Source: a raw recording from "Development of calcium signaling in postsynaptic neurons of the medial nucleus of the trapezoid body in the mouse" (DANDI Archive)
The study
The MNTB is a relay of glycinergic neurons in the auditory brainstem, each driven by a giant glutamatergic synapse, the calyx of Held. The authors image calcium in brainstem slices from mice aged one day to three weeks, spanning hearing onset (about day 12), while giving receptor agonists or electrical stimulus trains.

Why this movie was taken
It is one of many recordings made to compare receptor-driven calcium signals across ages, and was not chosen for what it shows. Slice from a female mouse, postnatal day 7. DHPG, an agonist of group I metabotropic glutamate receptors, is applied in a run that also tests the blockers MPEP and 'JNJ' (full name not given); times, order and doses are not stored. Left: widefield GCaMP fluorescence (brighter when calcium rises), fixed contrast, not bleach-corrected. Right: dF/F against the first 40 s, roughly bleach-corrected by region, black -7.1%, white +21.3%, dark grey no change. Paired light and dark edges suggest movement; slowly darkening cells may be bleaching; bands or uniform shifts may be optical. No motion correction. 100 frames, 0 to 1190 s, about 12 s apart (one in 4 raw frames), so brief events may be missed. Scale not recorded; view may be rotated or mirrored.

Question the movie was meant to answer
Does fluorescence in the cells change during the run with DHPG and the blockers, and if so when, where and in how many cells?

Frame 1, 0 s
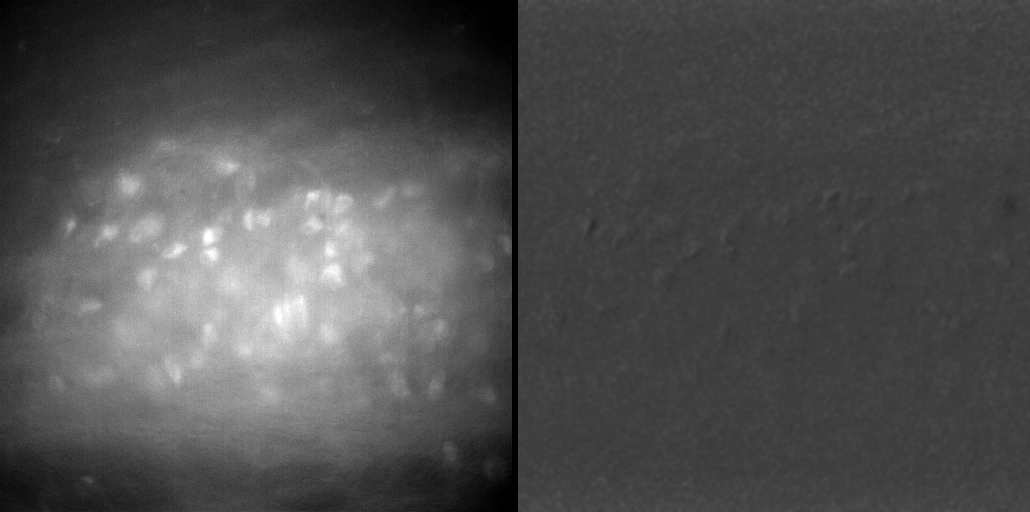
The MNTB neurons are at their resting baseline, with no calcium response evident yet. Several dozen GCaMP-expressing cell bodies, most probably the rounded glycinergic principal neurons, stand out from a glow of neuropil and out-of-focus cells, and dF/F is nearly flat. The faint paired edges around some somata fit slight tissue movement rather than calcium. Some cells are much brighter than others, but expression level, depth and resting calcium could each explain that, so brightness alone does not mark an active cell.

In other work, by postnatal day 7 most of these neurons carry a calyx of Held, whose glutamate drives AMPA and NMDA receptors for fast relay. Hearing has not begun, and slicing removes the spontaneous cochlear bursts that would normally excite the pathway, which may contribute to the quiet baseline.

DHPG bypasses the synapse and activates mGluR1 and mGluR5 directly. These receptors typically act through Gq and phospholipase C to make IP3, which releases calcium from the endoplasmic reticulum; influx through membrane channels can add to it. MPEP blocks mGluR5, and "JNJ" is probably an mGluR1 antagonist, so the run asks which receptor carries any response. An indirect response through neighbouring neurons or glia would also be possible.

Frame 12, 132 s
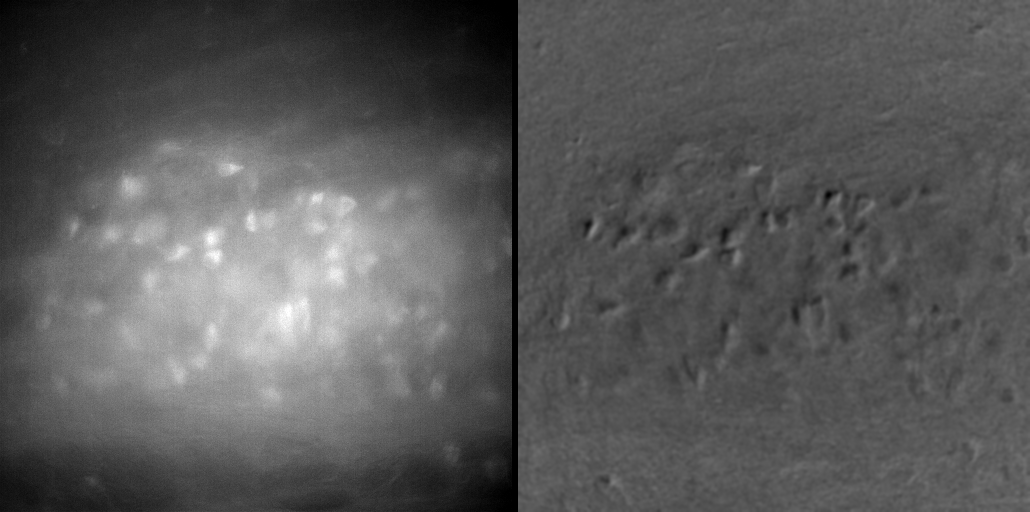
The MNTB neurons still show no convincing calcium response through 132 s. Instead, the tissue is slowly shifting: from about 48 s onward most somata gain a dark edge on one side and a light edge on the opposite side, in the same orientation across the nucleus, and these strengthen steadily. Calcium released within a neuron should brighten its whole soma, which no cell clearly does. Many cells also look softer, and some are darker than the surrounding neuropil, so they are probably moving out of focus, with bleaching possibly adding to it. Slice swelling or relaxation in the bath could cause this, but that is a guess.

The mild dF/F rise at 132 s is strongest in the cell-poor margins, so it is more likely optical than neuronal, as is the brief banding at 48 s. DHPG may not have arrived yet, or a blocker may already be present; this quiet cannot tell us which. Brief transients could also fall between frames.

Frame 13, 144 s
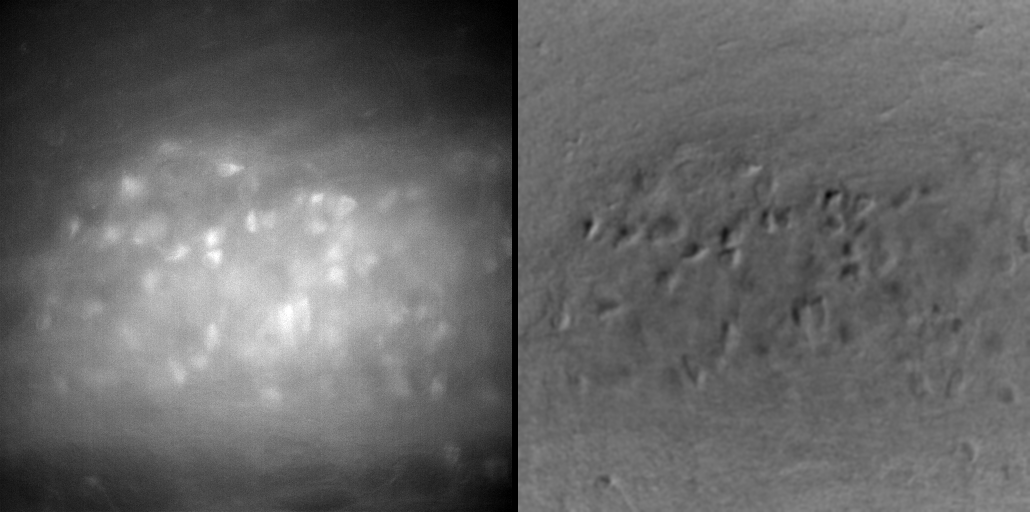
The MNTB neurons still show no calcium response of their own between 132 and 144 s. dF/F does rise, but as a smooth lift over the whole field, strongest in the dim, cell-poor tissue above and below the nucleus and weaker where the neurons are packed. No soma brightens as a unit against its neighbours: the same cells keep the same dark and light edges, so the displacement has barely advanced in these 12 s.

DHPG acting through mGluR1 or mGluR5 should raise calcium mainly in receptor-bearing cells, giving discrete responding somata. A small amount of light added everywhere would instead give the largest fractional change where baseline fluorescence is lowest, which fits this pattern. A change in bath level or solution is a possible source, but that is a guess. A diffuse rise in neuropil or glia is not excluded, though its spread beyond the nucleus makes it less likely.

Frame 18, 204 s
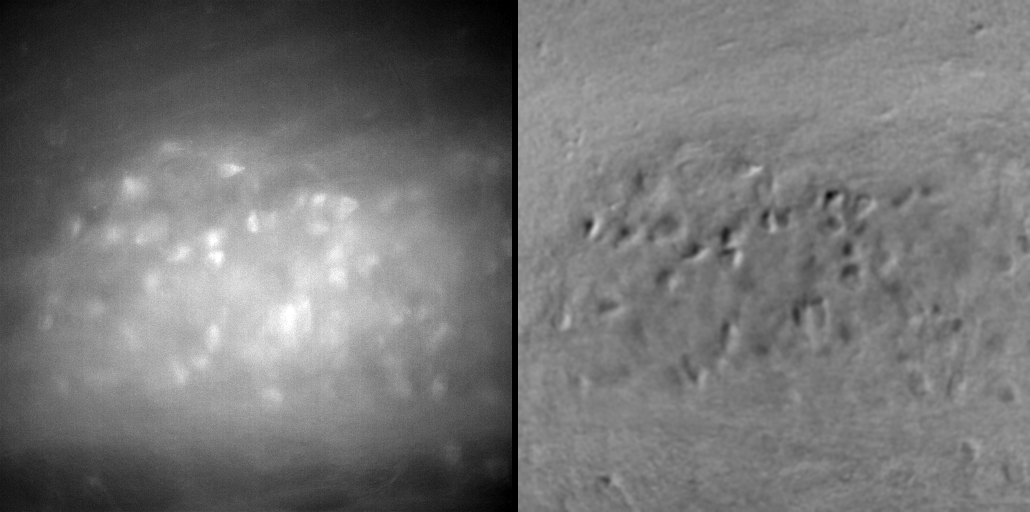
The MNTB neurons remain without a convincing calcium response of their own through 204 s, but the light rise that began by 132 s keeps building. dF/F over the packed nucleus climbs from about 3% at 144 s to 6% at 204 s with only one small setback. The cell-poor tissue on both sides climbs too, but also drops at 156 and 192 s and recovers between. Those drops form bands straight across the field and spare the nucleus, so two things overlap: a banded optical flicker and a slower lift shared by the whole field.

Receptor-driven release from the endoplasmic reticulum should start in individual neurons and lift somata above their surroundings, yet none does so. A shared lift of this kind could accompany a change of bath solution, perhaps DHPG arriving, but that is a guess.

The slice is still sliding at about its earlier rate, now by nearly a third of a soma width in all, and the initially bright somata keep losing contrast. One soma near the nucleus's edge looks faintly lighter as a diffuse patch, too weakly to count as a response.

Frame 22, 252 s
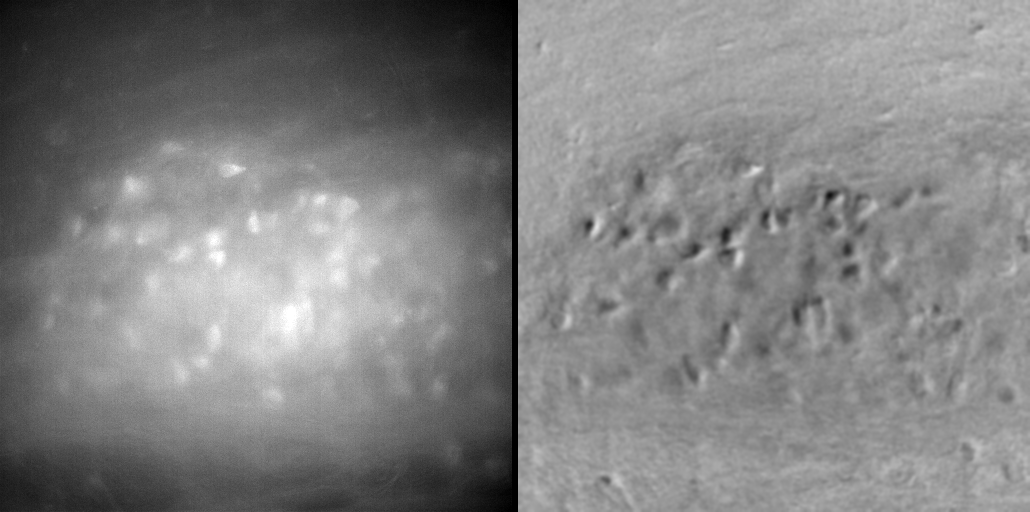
The MNTB neurons still show no calcium response of their own through 252 s, with no soma brightening as a unit against its neighbours. The shared light rise continues: dF/F over the nucleus moves from about 6% to 7.5%, nearly flat at 228 s. The cell-poor tissue around it dips at 228 s, as the banded flicker returns, then reaches its highest level at 252 s.

The slice keeps sliding slowly and the somata soften further. The faint patch over one soma noted at 204 s has strengthened a little. It has been growing gradually since about 132 s, alongside the softening of other cells, so a cell coming into focus explains it better than receptor-driven calcium, although the onset alone does not exclude a slow response.

In other work, group I receptor activation often produces calcium rises lasting seconds to minutes, so a strong, lasting response shared by many cells should have lifted somata above the tissue between them. Either DHPG has not taken effect, its receptors are blocked or weakly coupled to calcium here, or any rise is too diffuse to separate from the added light.

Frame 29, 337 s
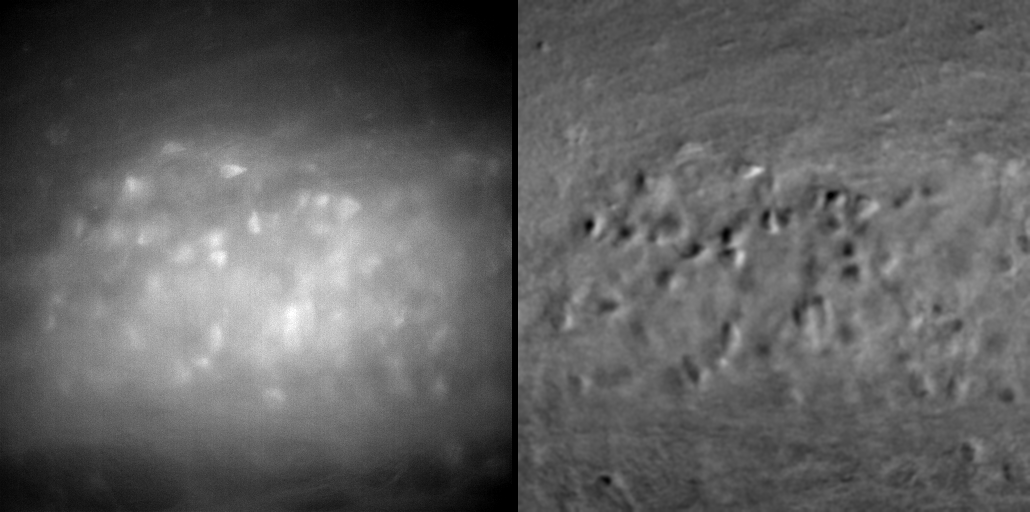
The MNTB neurons remain without a calcium response of their own through 337 s, while the shared light rise peaks and begins to end. dF/F over the nucleus reaches about 8% near 264 s, holds there until about 301 s, eases to 7% by 325 s and drops to 5% by 337 s. The cell-poor tissue around it also flickers at 276 and 301 s. At 337 s it loses about twice as much light as the nucleus in one step, because a flicker dip falls on top of the shared fall. The nucleus therefore looks lighter than its surroundings without having gained calcium.

The somata are carried up and down with the tissue between them, which fits light added to the whole field better than release from neuronal stores. A rise lasting about three minutes could mark a solution in the bath, possibly DHPG, but the drug times are unknown and a small diffuse calcium change could hide beneath it.

The slice is still sliding, more slowly toward the end, and the initially bright somata have lost around 40% of their contrast. A faint textured patch outside the nucleus's edge becomes clearer through 337 s, which slight movement or refocusing would explain.

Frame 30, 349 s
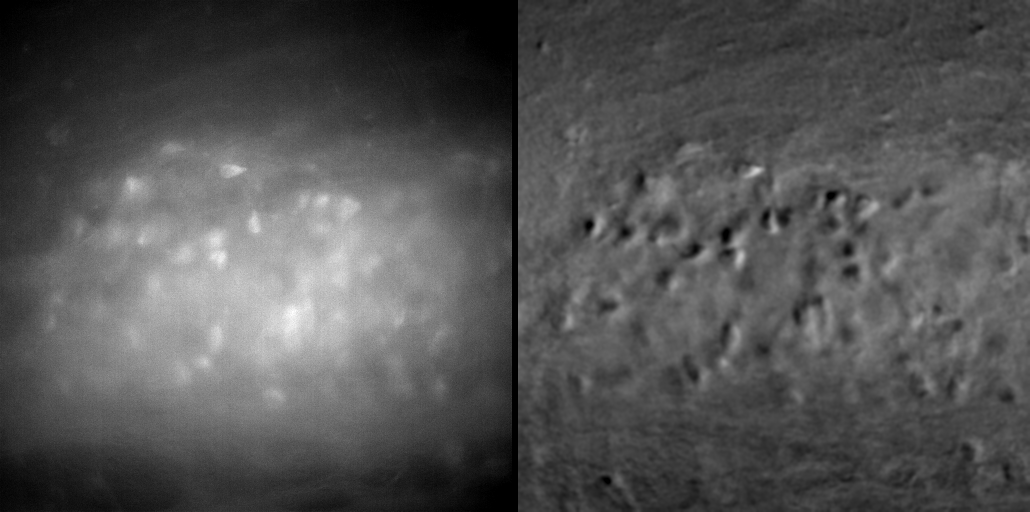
The MNTB neurons still show no calcium response between 337 and 349 s. The fall in light simply goes further, and the nucleus loses almost as much light as the cell-poor tissue on either side. In dF/F the surroundings darken more because they were dimmer to begin with. The nucleus therefore stands out for optical reasons, not because its neurons gained calcium. No soma brightens as a unit, and the same cells keep their paired edges in place, so the slice has hardly moved.

A real loss of resting calcium or GCaMP signal would be expected to show most clearly in the expressing somata. An equal loss of light everywhere instead favours removal of light that had been added across the field, perhaps by a change in the bath, though that is a guess. The fall has now lasted over several frames, so it is slower than frame-to-frame flicker. It could coincide with a solution change, but nothing here shows that DHPG or a blocker has arrived or left.

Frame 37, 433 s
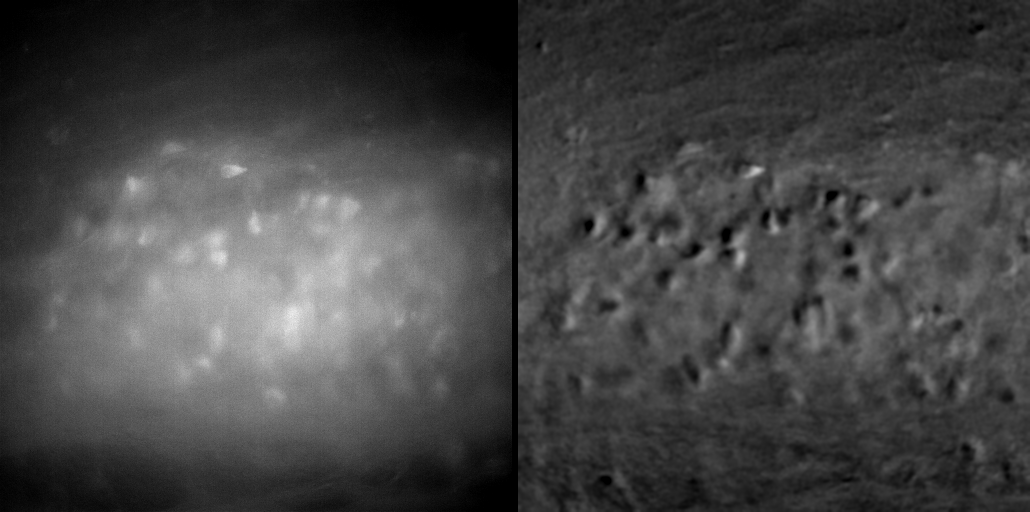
The MNTB neurons still give no calcium response of their own through 433 s. The shared light rise finishes ending: nucleus and cell-poor tissue lose similar amounts of light, mostly by 385 s, and then decline only gently. dF/F over the nucleus settles near 2%, close to its level before the rise, so this is a return toward baseline plus slow fading rather than a new response. The tissue beyond the nucleus ends slightly below its early baseline.

The blockers could lower resting calcium if glutamate were tonically activating mGluR1 or mGluR5, but that should darken receptor-bearing somata against the tissue between them as the light falls. They do not drop away during this fall. Loss of the light added earlier explains the first part better, and bleaching the gentler decline, although a small diffuse fall in neuronal calcium could be hidden within it.

The somata keep their paired edges and the slice moves little. Faint light patches and a dark streak sharpening at one end of the nucleus probably reflect slight local movement or refocusing. No strong, shared, lasting rise in the neurons themselves accompanied the raised-light period.

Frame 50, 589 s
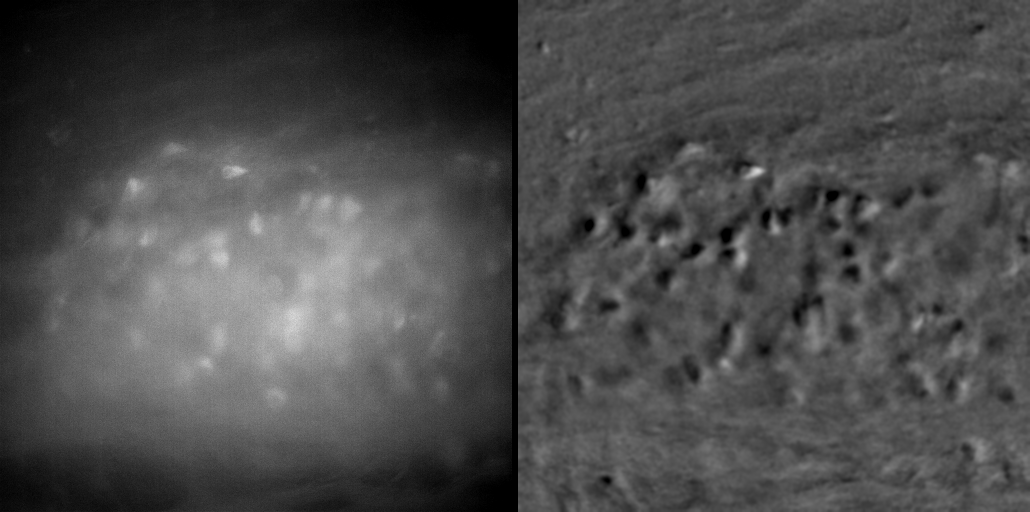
The MNTB neurons still show no calcium response through 589 s; no soma brightens as a unit. The cell-poor tissue jumps up at 505 s for a single sampled frame, is back down by 517 s, rises at 565 s, falls at 577 s and rises again at 589 s. These jumps appear in bands straight across the field and are absent from the nucleus, where fluorescence declines smoothly by about 3%. They therefore mark an optical flicker between two light levels, not a recovery of calcium or of tissue signal.

Bleaching is the simplest explanation for the nuclear decline, because the brightest tissue has the most signal to lose. A slow fall in resting calcium could look the same, but the dimming is spread through the tissue between somata as well.

The slice creeps on by about a tenth of a soma width, and the initially bright somata fall from about half to 40% of their starting contrast. A darker patch at one end of the nucleus and a new dark edge beside one bright soma fit this slow movement or refocusing. Whether DHPG has arrived, or is blocked, remains unresolved.

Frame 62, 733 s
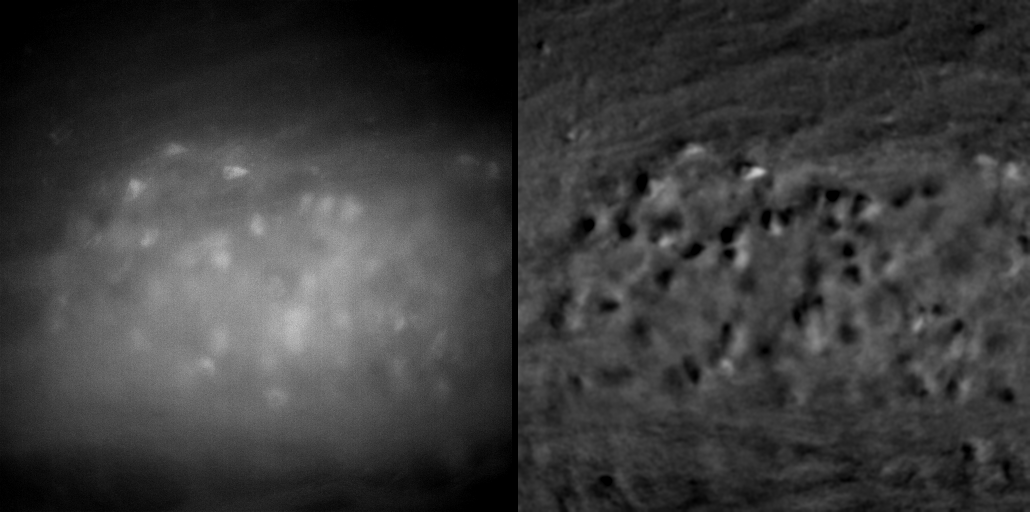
The MNTB neurons still show no calcium response between 589 and 733 s. GCaMP fluorescence in the nucleus fades smoothly by about 3%, as bleaching would produce, and no soma brightens as a unit. The slice still creeps by about a tenth of a soma width. The initially bright somata lose further contrast against the haze, falling from about 40% to 30% of its starting value, while a few other cells hold or gain.

The cell-poor tissue stays nearly level apart from abrupt dips at 649 s and again at 733 s. Both spare the nucleus and form bands across the field, so the neurons look relatively lighter at 733 s only because their surroundings dropped. This is the two-level flicker, unlike the fall near 337 s, when the nucleus dimmed as well.

Blocking tonic mGluR1 or mGluR5 activity could dim receptor-bearing somata, and the fading somata do darken against their neighbours. However, the fading is gradual and accompanies the slice's movement, so defocus and bleaching explain it more simply. If DHPG is present, it has evoked no strong, lasting, shared calcium rise.

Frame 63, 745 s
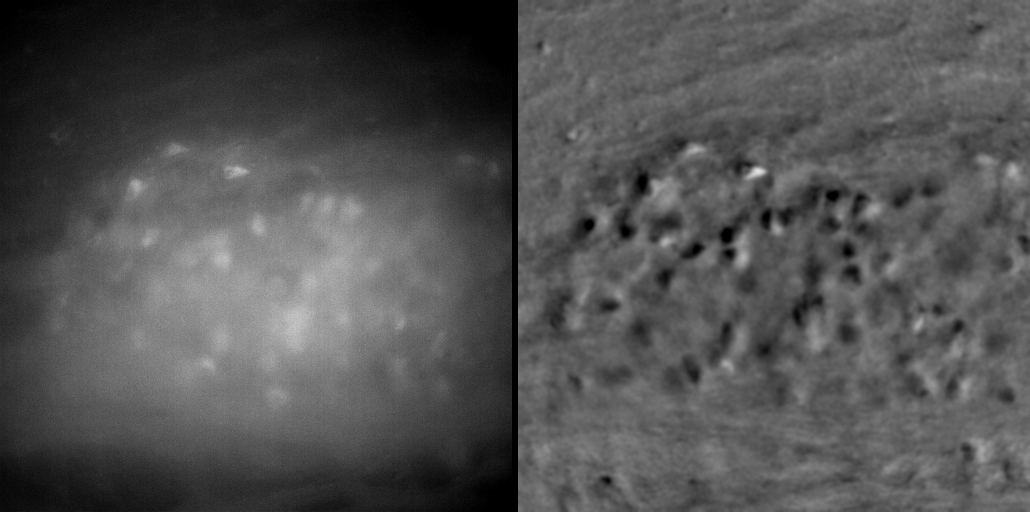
The MNTB neurons show no cell-specific calcium response between 733 and 745 s, but the nucleus as a whole brightens by about 2% in this 12 s step, its first clear lift since the earlier raised-light period ended. The cell-poor tissue on both sides rises by about twice as much light. Part of that is the banded flicker returning to its higher level; the remainder matches the gain over the nucleus. The same somata keep their dark and light edges, and none rises above its surroundings.

A lift shared by cell-rich and cell-poor tissue fits added light better than IP3-driven release in receptor-bearing neurons. It could be the start of another raised-light period, such as a new solution entering the bath, but one step cannot show whether it will last.

One soma-sized round patch near the side of the nucleus, already faintly dark before this step, stays darker than its surroundings. A low calcium level in that cell is possible, but slight movement or refocusing is as likely. DHPG's arrival remains unresolved.

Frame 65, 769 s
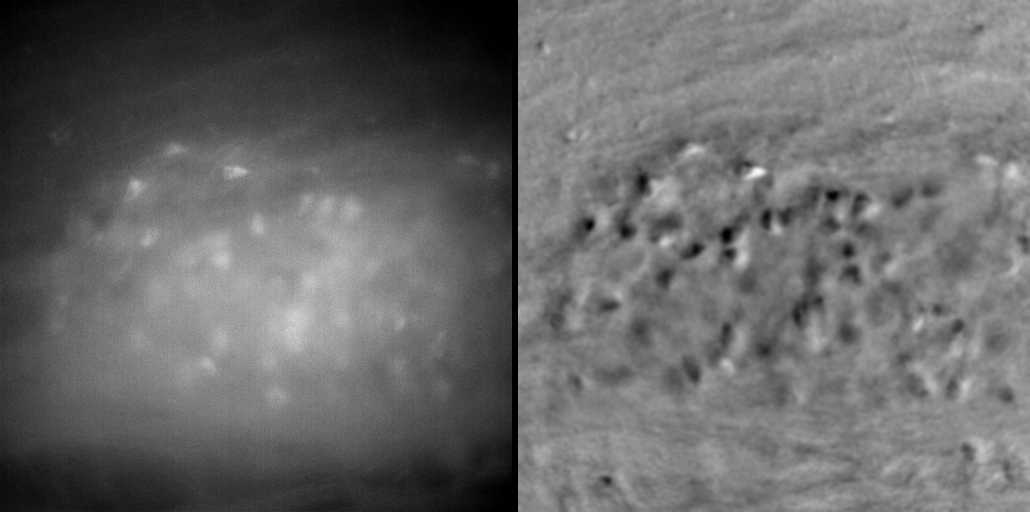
The MNTB neurons show no calcium response of their own through 769 s, but the lift over the nucleus continues in both steps, taking its dF/F from about 3% to 6%. The tissue beyond the nucleus hardly changes at 757 s, because a banded flicker dip offsets the lift, then jumps by 769 s as the dip ends. The somata are carried up with their surroundings and keep the same dark and light edges, so no new cells stand out and the slice has barely moved.

DHPG acting on mGluR1 or mGluR5 should favour receptor-bearing cells. This rise is smooth and similar in absolute light in cell-rich and cell-poor tissue, so it looks larger in dF/F where fluorescence is dimmest. Light added across the field, perhaps with a solution change, explains it best. A diffuse rise in neuropil or glia could contribute, but its spread beyond the nucleus argues against a specifically neuronal source.

The round dark patch noted at 745 s persists but does not deepen, and it lifts along with the tissue around it. That fits a lasting focus or position change better than a progressive calcium fall in one cell.

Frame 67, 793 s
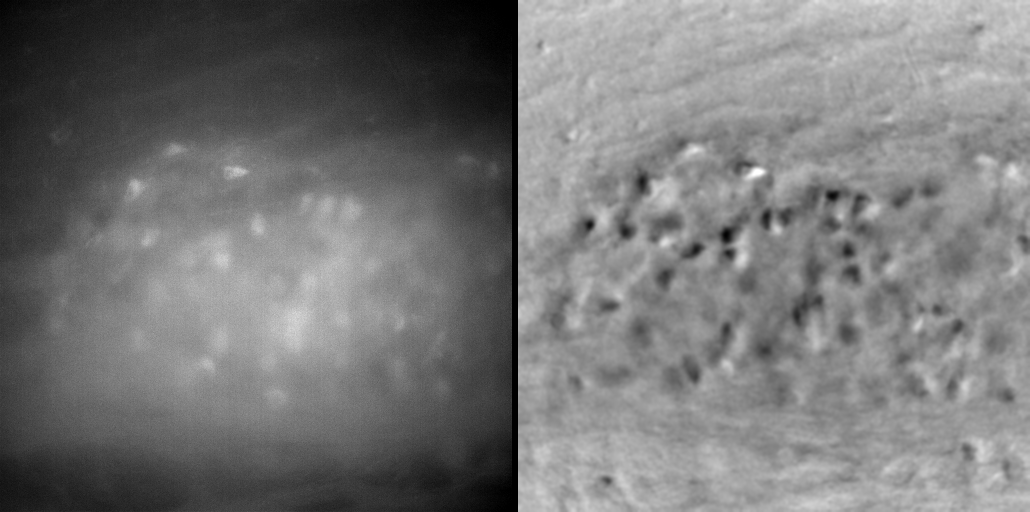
The MNTB neurons still show no calcium response of their own between 769 and 793 s. The shared light rise continues in both steps: dF/F over the nucleus goes from about 6% to 7%, and the cell-poor tissue climbs steadily from about 8% to over 11%. The nucleus now looks darker than its surroundings because a similar amount of added light makes a larger fractional change in dim tissue, not because its neurons have lost calcium. The same somata keep their dark and light edges, none brightens as a unit, and the slice is almost still.

The nucleus has now brightened for about a minute since the 733 s dip, without reversing, so this is slower than frame-to-frame flicker. A lasting rise could coincide with a solution change, but DHPG acting on mGluR1 or mGluR5 should pick out receptor-bearing somata. Light added across the field remains the simpler explanation, although a weak, diffuse rise in neuropil or glia could be hidden within it.

